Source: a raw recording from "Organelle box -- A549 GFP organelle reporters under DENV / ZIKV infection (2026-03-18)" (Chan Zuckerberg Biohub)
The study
Live A549 human lung adenocarcinoma cells, each well carrying one of six GFP-tagged organelle markers, were imaged in 3D every 6 h on a spinning-disk confocal in two uninfected wells, one Dengue-infected well and one Zika-infected well. The collection allows organelles and cell shape to be compared with and without infection.

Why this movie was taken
It is one uninfected control field (well A5) of the ATP1B3 set, which has 16 control, 9 Dengue and 8 Zika fields. It was not chosen for what it shows and may be uneventful. Left: GFP-ATP1B3, a plasma membrane marker, as a maximum projection that may not span the cells' whole depth; gamma 0.7, fixed contrast, bright parts can saturate. Right: label-free phase, one plane, reconstructed from brightfield. No nuclear or infection channel is shown. There are only 4 frames, at 0, 6, 12 and 18 h after the first; 0.353 µm per pixel. Cells can move, divide or detach unseen between frames. Bleaching, drift and focus are not corrected. Fields of one well may overlap and are not independent replicates.

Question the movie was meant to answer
Without virus, do cell number, shape and arrangement, and the level and distribution of GFP-ATP1B3, change or stay the same over 18 h?

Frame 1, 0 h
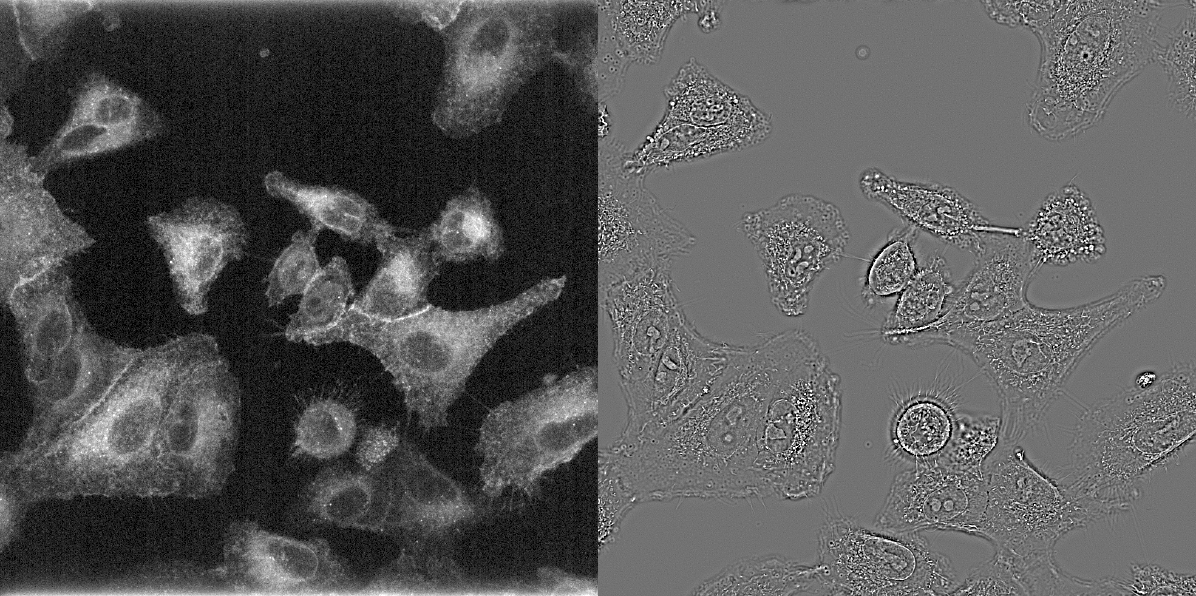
These A549 lung carcinoma cells carry GFP on ATP1B3, the β3 subunit of the Na⁺/K⁺-ATPase. The catalytic α subunit uses ATP to export three Na⁺ and import two K⁺, sustaining ion gradients, volume and membrane potential. Known work shows that a β subunit must pair with α in the ER for the pump to fold and reach the surface. GFP therefore reports both surface protein and protein in transit.

Both pools appear here. ATP1B3 outlines cell margins and fine protrusions and is strongest along some cell-cell contacts, where two apposed membranes seen edge-on add their signal, although enrichment there is possible. It also fills the perinuclear cytoplasm and rims the dark nuclei, probably in ER, with brighter patches beside some nuclei that may be Golgi or endosomes.

The culture is subconfluent: broad, flat cells form islands, while others are isolated or elongated, with open substrate to spread into. One cell has rounded up, ringed by fine radial fibres that probably still anchor it; mitosis is likely, but without a DNA marker detachment remains possible. Two small adjoining cells could be recent daughters.

Without virus, the coming frames test how far growth, movement and pump distribution change by themselves over 18 h.

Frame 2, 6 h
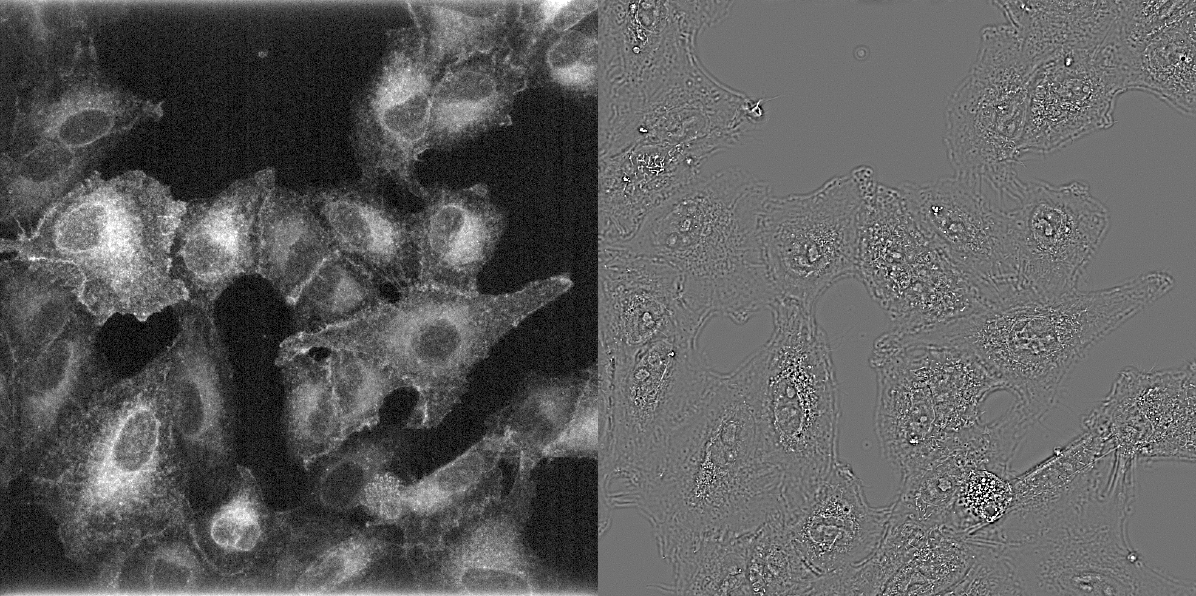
The cells have spread, moved and joined over 6 h, raising their cover from about half to 70% of the field, so islands and single cells now form a more continuous network. More cells occupy the field, roughly 25 whole nuclei against 19, through division, immigration or both. Actin-driven protrusion probably powers the spreading: a broad cell now shows a scalloped, ATP1B3-rich margin, consistent with ruffled or folded membrane, or with overlap onto its neighbours. The large tapered cell kept its long process almost in place, so motility differs between cells.

The rounded cell is gone. Two flat cells sharing an ATP1B3-lined border lie within about 10 µm of its former position; they may be its daughters, which would favour mitosis over detachment, but neighbours could also have moved in. The two small adjoining cells have probably flattened in place: two broad cells sharing a bright border now lie there, as daughters spreading after an earlier division would. The compact, vesicle-filled body that touched the rounded cell at 0 h has probably moved about 20 µm, becoming rounder and lying between two other cells; it may be stressed or dying.

ATP1B3 keeps both its perinuclear and surface pools, and new contacts carry it. Brightness varies between cells without a clear overall shift, so the cells rearrange without an obvious change in pump trafficking.

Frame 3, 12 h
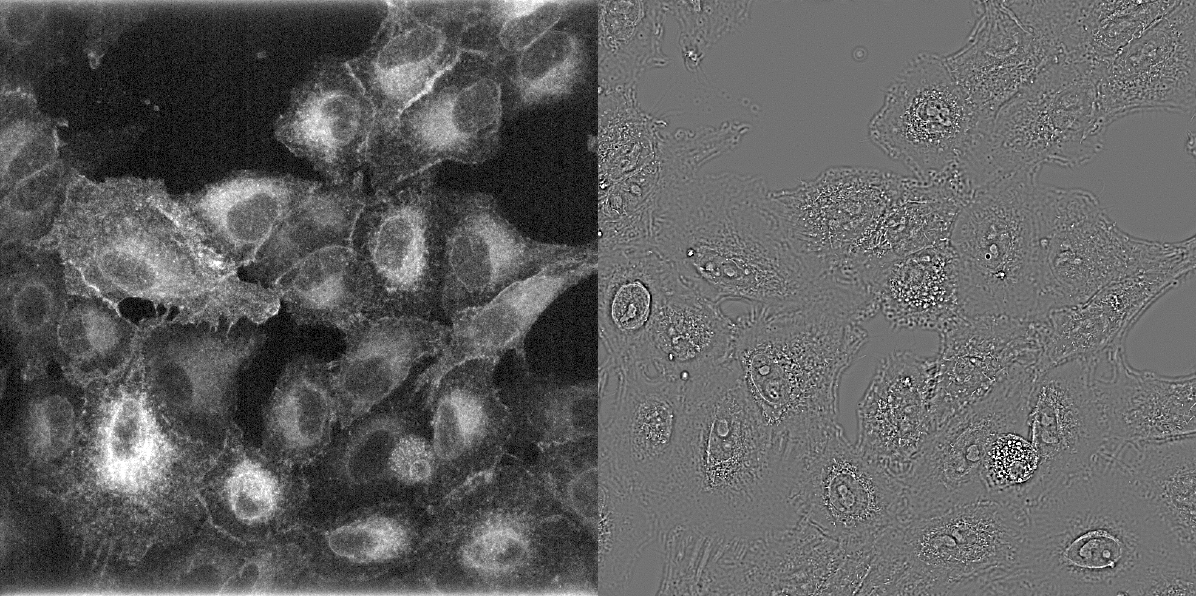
The sheet keeps remodelling: cells have closed nearly all of the lower-right gap and about half of the central one, while cells at the upper left have withdrawn and bared substrate. This fits local crawling and spreading more than a uniform advance. The tapered cell has probably moved along its long process: a narrower, similar cell now lies further that way, trailing fine ATP1B3-positive strands that look like retraction fibres. That would make the process its front, although 6 h gaps leave its identity uncertain.

The ruffled cell has extended a lobe with spiky edges. One bright ATP1B3 line follows its lower border, much as at 6 h, and a new one crosses it beside the cell with bright perinuclear signal; both suggest folds or overlap with neighbours. No cell is clearly rounded for mitosis, so any division went unseen.

The compact vesicle-filled body persists beside the same large, dim nucleus, now rounder and with a ring inside; both have moved about 17 µm the same way, as if attached or carried together. It has not visibly broken up; a dying or engulfed cell remains possible.

ATP1B3 retains both pools. Two lower-left cells have brighter perinuclear signal, from more protein or thicker cell bodies, but most show no such shift.

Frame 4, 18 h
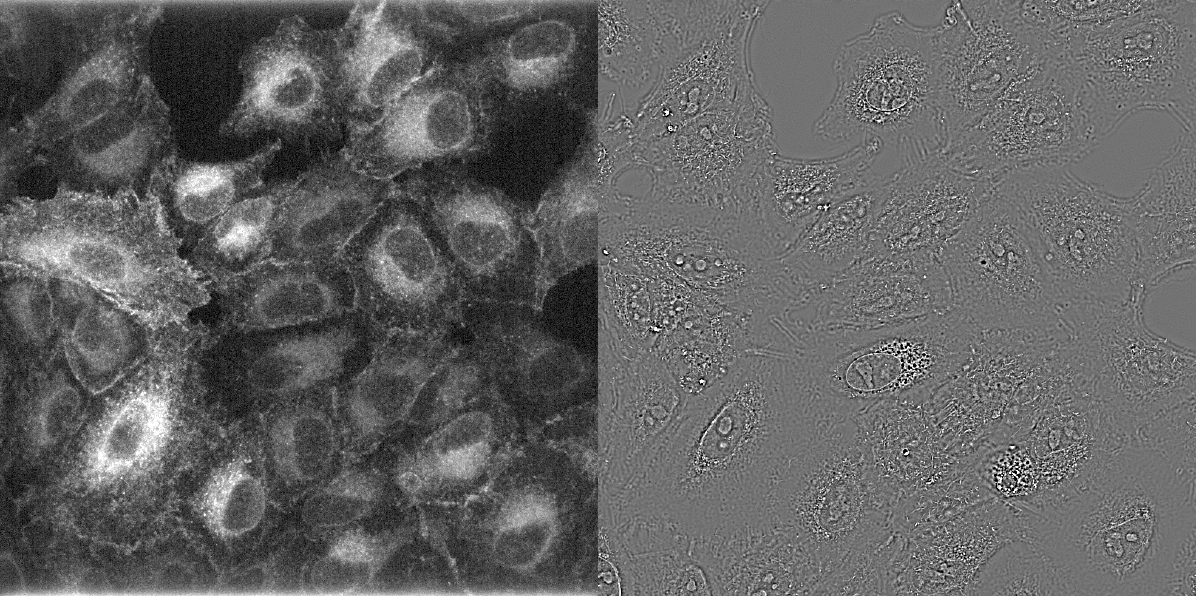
The sheet has kept filling in, to about 90% cover, through local crawling and spreading and probably a division. Where one cell with bright perinuclear ATP1B3 lay beside the ruffled cell, two smaller cells now sit with nuclei facing and bright perinuclear patches on opposite outer sides. That mirror arrangement suggests daughters, with mitosis unseen between frames. Even so, the field holds roughly as many nuclei as at 12 h, so spreading probably explains much of the closure.

Cells at the upper left have moved back onto the substrate bared earlier, so that withdrawal was temporary. A dim cell with coarse vesicles has crawled about 35 µm into the central gap. The tapered cell has left its place, perhaps toward the right edge. The ruffled cell has shifted about 12 µm left and its lobe has drawn back. The line along its lower border is still there, suggesting a lasting contact or overlap, while the line that crossed it at 12 h has given way to a scalloped edge, as a transient fold or overlap would.

The vesicle-filled body persists in phase, but its speckled ATP1B3 has faded, leaving mainly the small ring already seen at 12 h, consistent with degradation or a shift in depth. It now lies against a neighbour with bright perinuclear signal, away from any large, dim nucleus, which weakens the case that the earlier dim cell had engulfed it.

Over 18 h, this uninfected field becomes more crowded and rearranged, while ATP1B3 keeps its surface and perinuclear pools without an obvious field-wide change.

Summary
These A549 cells display ATP1B3, the Na⁺/K⁺-ATPase β3 subunit. Known work shows that β subunits pair with a catalytic α subunit in the ER, and that only assembled pairs leave for the surface (PMC8192048), where the pump maintains ion gradients and volume. At 0 h, separate islands and single cells leave about half the substrate bare, and one rounded cell held by radial fibres is probably in mitosis. By 6 h cells have spread and joined into a network; two flat cells near the rounded cell's former position may be its daughters, and a small adjoining pair has probably flattened in place. Between 6 and 12 h, the lower-right gap nearly closes and the central one shrinks by half, while cells at the upper left withdraw. The tapered cell probably moves along its process, leaving apparent retraction fibres. By 18 h the upper-left gap is largely covered again, and a mirror-arranged pair suggests another division. Throughout, ATP1B3 marks surface and perinuclear pools, the latter probably ER and other secretory or endosomal compartments. Local protrusion, retraction and probably division thus crowd the sheet without obviously disrupting pump trafficking.

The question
The movie answers partly. Cell number and arrangement change: about 19 whole nuclei at 0 h become 25 at 6 h and about 28 at 12 and 18 h, give or take a few at the edges, though division cannot be separated from immigration. Cells cover about 50, 70, 80 and 90% of the field in turn. Isolated and elongated cells give way to more broadly connected ones, while the upper left at 12 h shows that gaps can also reopen. ATP1B3 distribution stays broadly the same, with surface and perinuclear signal in all four frames. Its mean level over cell-covered area falls only about 5%, within the uncertainty of drawing cell edges, although a few cells brighten at 12 and 18 h. Two other control fields, one from each well, also fill in with nearly flat signal. Bleaching, focus, projection depth and saturation leave small changes unresolved, and a few fields cannot represent all controls.

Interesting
1. A large lower-left cell, apparently in place throughout, has perinuclear ATP1B3 at least 30% brighter at 12 and 18 h, with some of it saturated. It may make or retain more pump, or its cell body may have thickened. In 293 cells, overexpressed β1 was retained in the ER, perhaps because α was limiting, though that study argues neither subunit may set the pump's total level (PMC11242325). The brightening is fairly sure, the cause is not. Z-stack integration with α-subunit, ER and Golgi staining would test this.

2. A compact vesicle-filled body, already touching the rounded cell at 0 h, lies beside a large dim nucleus at 6 and 12 h and against a different, brighter cell at 18 h. Its speckled ATP1B3 then fades to a small ring first seen at 12 h. This could be engulfment and digestion, or a dying cell carried on or between its neighbours; the change of partner favours the latter slightly. Confidence is low. Imaging every few minutes with LAMP1, a pH-sensitive dye and a death marker would distinguish these.

3. The ruffled cell keeps a scalloped, ATP1B3-rich edge and a bright line along its lower border from 6 to 18 h, while a second line crossing it appears only at 12 h. The lasting line is probably a contact or overlap, and the brief one a fold or overlap; selective pump recruitment is less likely, with moderate confidence. Comparing ATP1B3 with a neutral membrane dye and actin in 3D would test enrichment.

